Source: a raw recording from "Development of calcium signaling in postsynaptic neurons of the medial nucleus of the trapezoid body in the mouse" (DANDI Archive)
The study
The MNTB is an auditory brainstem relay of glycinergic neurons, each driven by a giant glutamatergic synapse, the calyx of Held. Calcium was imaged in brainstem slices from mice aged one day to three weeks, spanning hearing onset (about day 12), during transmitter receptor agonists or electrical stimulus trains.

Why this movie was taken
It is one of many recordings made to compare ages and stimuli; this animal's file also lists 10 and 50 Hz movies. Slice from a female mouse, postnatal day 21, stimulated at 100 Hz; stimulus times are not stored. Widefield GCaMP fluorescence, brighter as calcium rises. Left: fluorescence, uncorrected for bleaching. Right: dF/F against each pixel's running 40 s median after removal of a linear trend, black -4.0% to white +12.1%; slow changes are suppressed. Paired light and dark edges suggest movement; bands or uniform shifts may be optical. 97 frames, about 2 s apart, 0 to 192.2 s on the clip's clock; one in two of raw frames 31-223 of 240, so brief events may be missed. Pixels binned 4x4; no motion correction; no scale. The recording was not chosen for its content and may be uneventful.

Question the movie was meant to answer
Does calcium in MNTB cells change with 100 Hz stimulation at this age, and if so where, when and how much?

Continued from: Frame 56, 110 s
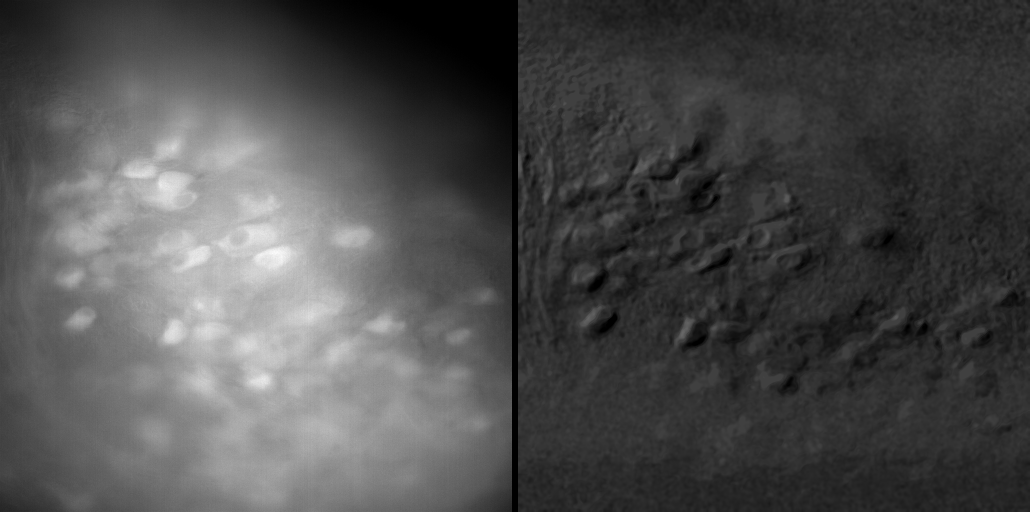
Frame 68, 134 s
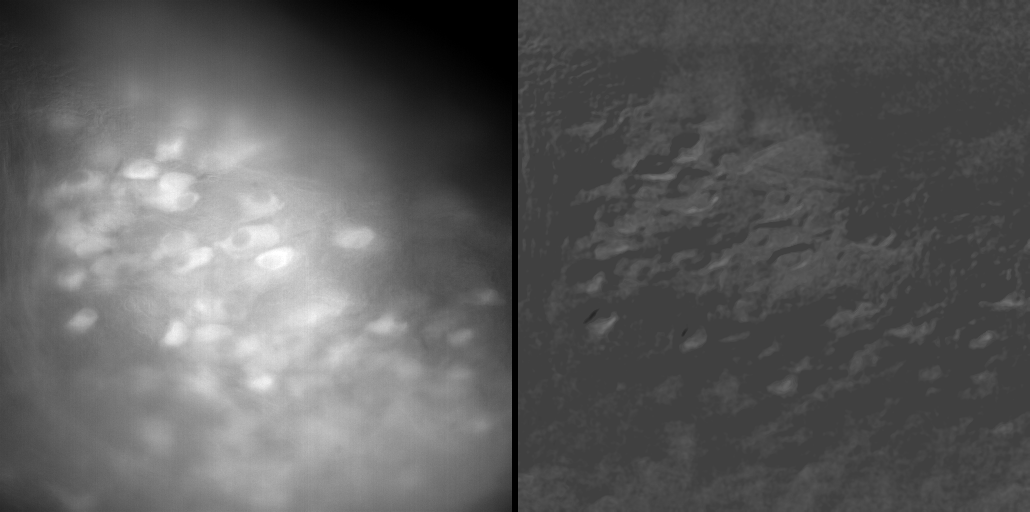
The tissue bordering the upper cluster of MNTB somata does not finish recovering: from 110 to 134 s its fluorescence stays about 5-6% above distant tissue, well above the 2% at 92 s. The dF/F falls below zero by 114 s because distant tissue dims too and the running baseline now contains the event. A matched comparison with frames before the rise shows the lasting gain as a ring around a little-changed core of the nucleus. Calcium held high for this long is possible, but tissue that bulged and stayed in a new focal position fits a closed ring better.

By 134 s, a mottled patch about 1-2% above baseline overlaps the earlier site and the central region. It adds only about 1% to the local excess and no soma fills uniformly, so there is little sign of renewed drive. The outer side of the ring gains 1-2% on distant tissue meanwhile.

The slice drifts back between 114 and 122 s, then past its median position: the somata's paired edges fade and reappear reversed by 126-130 s, so the bright crescents are displacement. Straight-bordered dimming at 126 s is probably optical. The nearly uniform 0% at 130 s does not prove quiet cells, because a shared brightness change can make that frame most pixels' median. This may also sharpen the patch's borders at 134 s.

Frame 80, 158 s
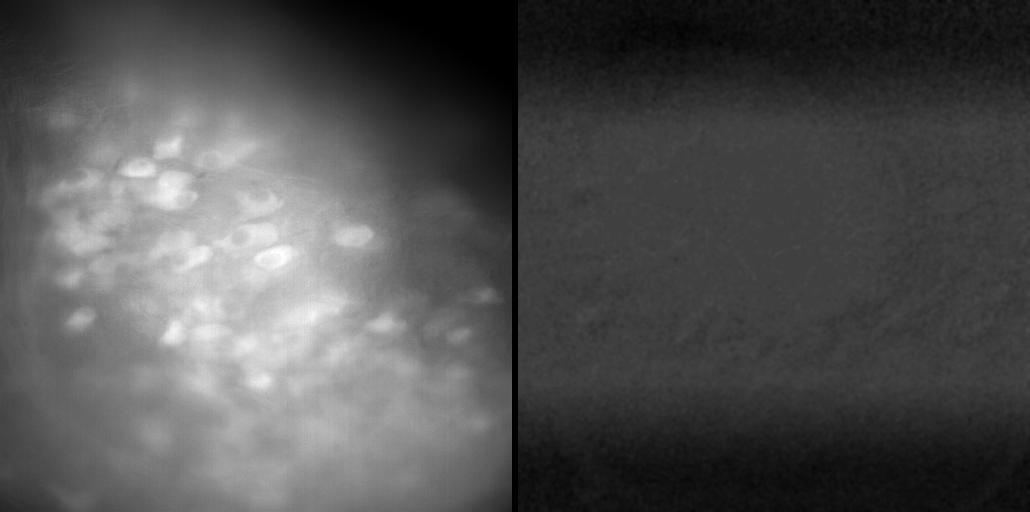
The MNTB neurons and surrounding neuropil show no second rise comparable to the 98 s peak, but the earlier gain does not reverse. The patch around the upper cluster and central cells stays about 1-2% above the running baseline at 138 s, weakens from 142 to 150 s and is gone from dF/F by 154 s. In the fluorescence itself, that tissue still exceeds distant tissue by about 6%, because the running baseline has absorbed a sustained change. The lower and lateral margins of the ring gain a little while the core stays level, and cells at the lower margin grow slightly clearer. Slow outward refocusing or tissue swelling fits this better than calyceal drive, which should fill somata.

No soma fills and decays. The dark patches beside upper and central somata at 146-150 s sit near 0% within slightly brighter tissue, so they probably reflect small position or baseline differences rather than calcium loss. The straight-bordered dimming at 158 s crosses cells and tissue beyond the nucleus, so it is probably optical. Quiet cells fit an absence of further drive, but also responses too small or brief to detect.

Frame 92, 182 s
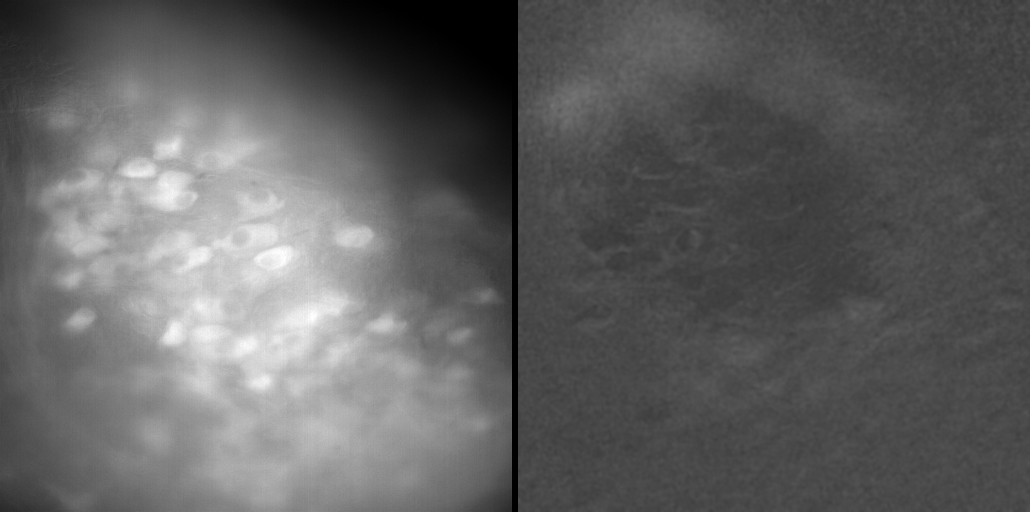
The MNTB somata remain without a train-like calcium rise, while the ring of brightened tissue around the nucleus extends outward. Cells and neuropil stay near the running baseline through 166 s as the straight-bordered dimming lifts, which supports its optical origin. Between 174 and 182 s, a diffuse patch emerges on the outer side of the upper cluster, reaching about 2% dF/F. Its fluorescence climbs from about 5% to 8% above its early level relative to distant tissue, and the lower and lateral margins gain about 1%. Renewed calcium entry into axons or deeper cells is possible, but the signal is far weaker than the 98 s peak and spreads over seconds to tens of seconds.

From 170 s, the upper and central nucleus looks darker than its surroundings, by about 1% or less. Its fluorescence is almost level relative to distant tissue, so this is the inside of the ring being outpaced by its rim, not cells losing calcium.

Cells near the lower margin become clearer over the same interval, as central cells did earlier, so focus is probably changing progressively from the core outward. A slice that is swelling or slowly lifting could do this. By 182 s, thin crescents mark one side of many somata and a partial ring surrounds a central cell's nucleus, without cytoplasmic filling, which also suits displacement or refocusing.

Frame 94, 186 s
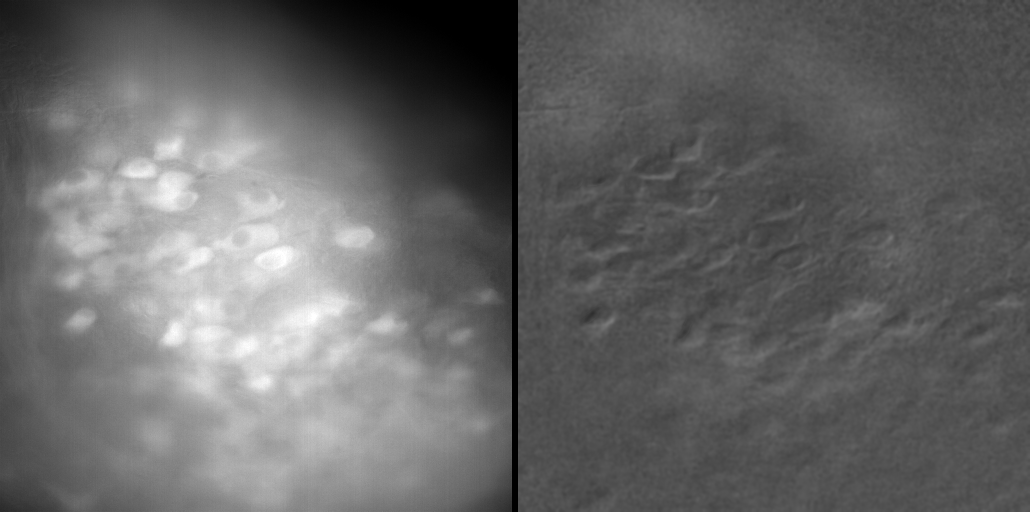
The MNTB neurons still show no train-like calcium rise; the slice moves instead. From 184 to 186 s, somata across the upper, central and lower nucleus gain a light edge opposite a dark one, with the same orientation in widely separated cells. Calcium entering during repetitive firing should fill the cytoplasm rather than darken one side of each cell, so this is probably a shared displacement that builds on the crescents at 182 s.

The signal outside the upper cluster does not fade: it stays about 2% above the running baseline and about 8% above its early level relative to distant tissue. It only stands out less because the surrounding tissue brightens by about 1%. A calcium load that was being cleared should decline, so sustained refocusing or tissue swelling remains the simpler reading.

One lower cell group, already slightly bright at 182 s, reaches about 2% with broader filling than its neighbours. It lies on the lower margin of the ring, where cells have been growing clearer, so focus is more likely than slight recruitment.

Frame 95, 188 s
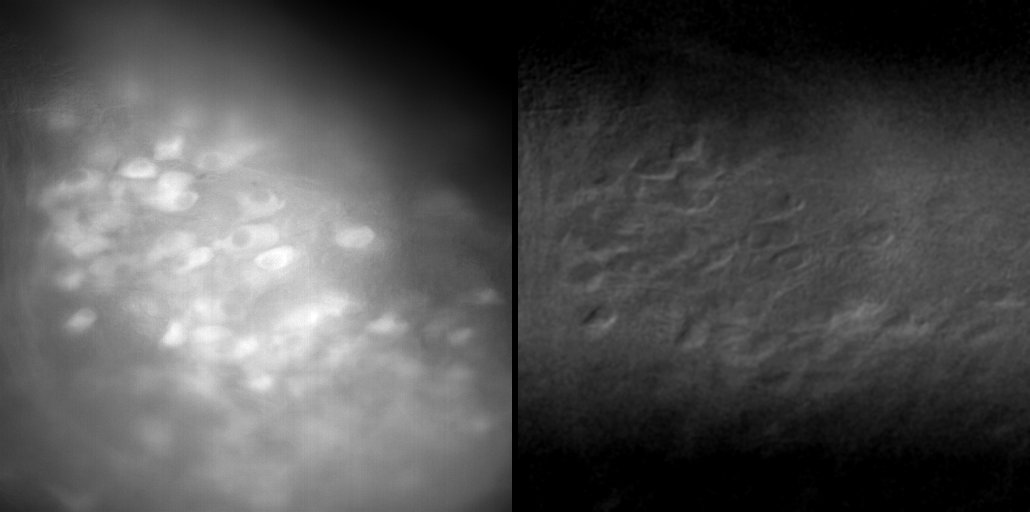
The MNTB neurons show no new calcium response between 186 and 188 s. Tissue along two opposite margins darkens to about 4% or more below baseline, but the borders run straight across cells, neuropil and the area beyond the nucleus. Synaptic drive and calcium clearance would follow fibres or cells, and a real fall this large within 2 s is implausible in neurons already near rest, so this is probably optical. It could hide small responses at those margins.

Somata between the margins keep the same paired edges, so the slice remains displaced and no soma fills uniformly. The lower cell group still stands at about 2% while its surroundings dim slightly, so it has not decayed with the shared change. That leaves weak, sustained calcium entry possible, but its flanking edges also persist, and an unchanged displacement or focus offset explains both more simply. The weak signal outside the upper cluster cannot be judged under the dimming.

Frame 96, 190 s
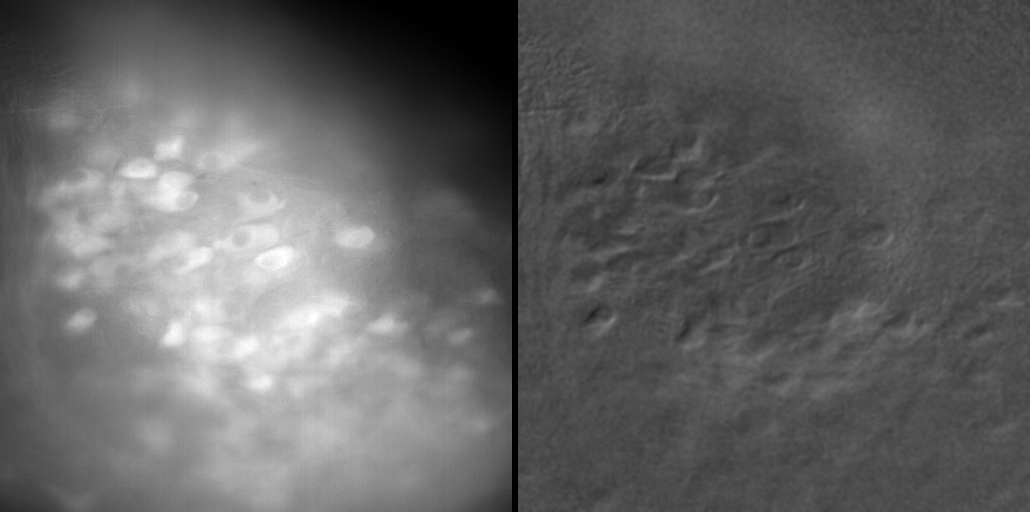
The MNTB neurons stay near resting calcium, with no train-like response between 188 and 190 s. Both dimmed margins return to about baseline within 2 s, and the dark tissue beyond the nucleus recovers with them. That rapid, shared reversal supports an optical cause. It also reveals no local response that the dimming had hidden, although a brief one could have been missed.

The somata keep the same paired edges, so the slice has not moved back. A central cell's nucleus is outlined more clearly, but its cytoplasm does not fill, which suits slight displacement or refocusing better than calcium entry. The lower cell group remains about 2% above baseline, neither building nor decaying. Weak sustained calcium is possible, but a fixed position or focus offset is simpler.

Outside the upper cluster, a diffuse signal of about 1-2% is visible again at the same strength relative to distant tissue as before the dimming, so this tissue is not clearing a calcium load. The upper and central nucleus stays slightly darker than this rim, as it has since 170 s, because its fluorescence has stayed level while the rim gained.

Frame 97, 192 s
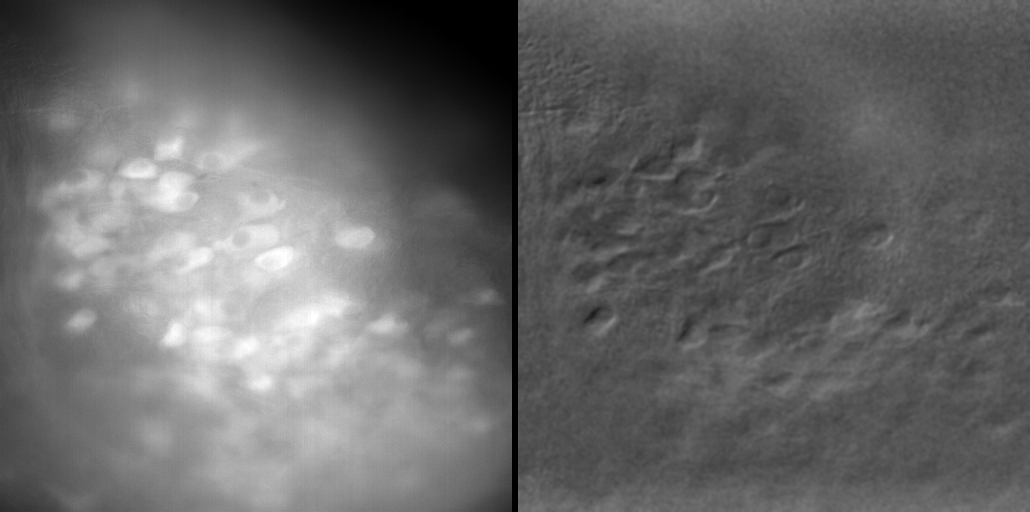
The MNTB neurons end the clip with no new response between 190 and 192 s. The somata keep the same paired edges, and the central cells' cytoplasm does not fill around their nuclei. The lower cell group stays about 2% above baseline and the diffuse signal outside the upper cluster about 1-2%, so neither behaves like a train-evoked rise and decay. Slight brightening along two opposite margins extends beyond the nucleus and is probably optical.

Over the whole movie, the only strong candidate is the cloud bordering the upper cluster, which rose abruptly from 94 s and peaked at 98 s, at or above the 12% display limit. Other recordings in this dataset brighten at about the same time, so a train probably triggered it. Its excess over distant tissue fell from about 11% to 5% by 110 s, but never returned to the 2% seen just before, and a ring of brighter, refocused tissue then widened to the end. The quick part may be calcium in axons, dendrites or deeper cells; the lasting part is more likely a change in focus or tissue shape. The in-focus somata showed no clear matching response. Strong calcium buffering, brief spikes or cut inputs could explain that, but this movie cannot show that these neurons failed to respond.

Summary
MNTB neurons relay auditory timing: each calyx of Held releases glutamate that fires its principal neuron, which then inhibits its targets with glycine. Firing admits calcium, which buffers, pumps and mitochondria clear.

In this slice, most in-focus somata showed no train-like response. A weak patch around the upper cluster appeared at 64 s and persisted under the movement that followed; shared dimming around 78-86 s was probably defocus plus an optical drop. From 94 s, tissue bordering the upper cluster brightened abruptly, reaching at least 12% dF/F (the display limit) at 98 s. Its excess over distant tissue rose from about 2% at 92 s to 11% at 98 s, then fell to 5% by 110 s. It never cleared: the running baseline hid a lasting gain, which formed a ring around a little-changed core and widened until 192 s. Central cells came into focus by about 98 s and lower ones after about 140 s, so part of the change is probably tissue deformation. Repeated displacement gave somata paired edges, still present at 192 s.

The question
The movie answers this only partly. A regional rise occurred around 94-110 s, strongest in tissue bordering the upper cluster. Two other 100 Hz recordings, at postnatal days 21 and 7, first brighten at 94 and 92 s on the same clock, and a three-train recording responds at about the equivalent of 90 s, so a train probably triggered it. About half the peak excess decayed, halving its way to a plateau in about 4 s; this could be calcium in axons, dendrites or deeper cells, but those other slices also moved or refocused, so focus or scatter could contribute. In-focus upper-cluster somata rose 5-6% from 90 to 98 s, slightly less than the tissue around them, so no separate somatic response was shown. Stored stimulus times are lacking, and sampling every 2 s, movement and the running median could hide brief, small or sustained responses.

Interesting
1. The rise has a quick part that decays and a lasting part that does not. The quick part is slower than GCaMP's calcium release, about 1-5 per second at 20 °C (PMC5138832), so slow clearance, continuing activity or focus must prolong it. Confidence that it is stimulus-linked is moderate; that it is calcium, low to moderate. Timed trains, a calcium-insensitive reference dye, and tetrodotoxin or glutamate-receptor block would test this.

2. A ring of brightening spreads slowly outward from the nucleus, with weak changes starting before the likely train, and cells sharpen from the core outward. Slow swelling or lifting of the slice is most likely; stimulation can swell neurons and glia in other slices (PMC3585794). The spread is clear, its cause uncertain. Repeated z-stacks with and without stimulation would decide.

3. A blurred cell group beside the upper cluster gained about 12% from 90 to 98 s, twice as much as its surroundings, and kept much of this contrast. Focus drift is most likely, because it also became clearer, but calcium could have risen in deeper cells. Confidence in calcium is low. Optical sectioning with ratiometric imaging would separate these.

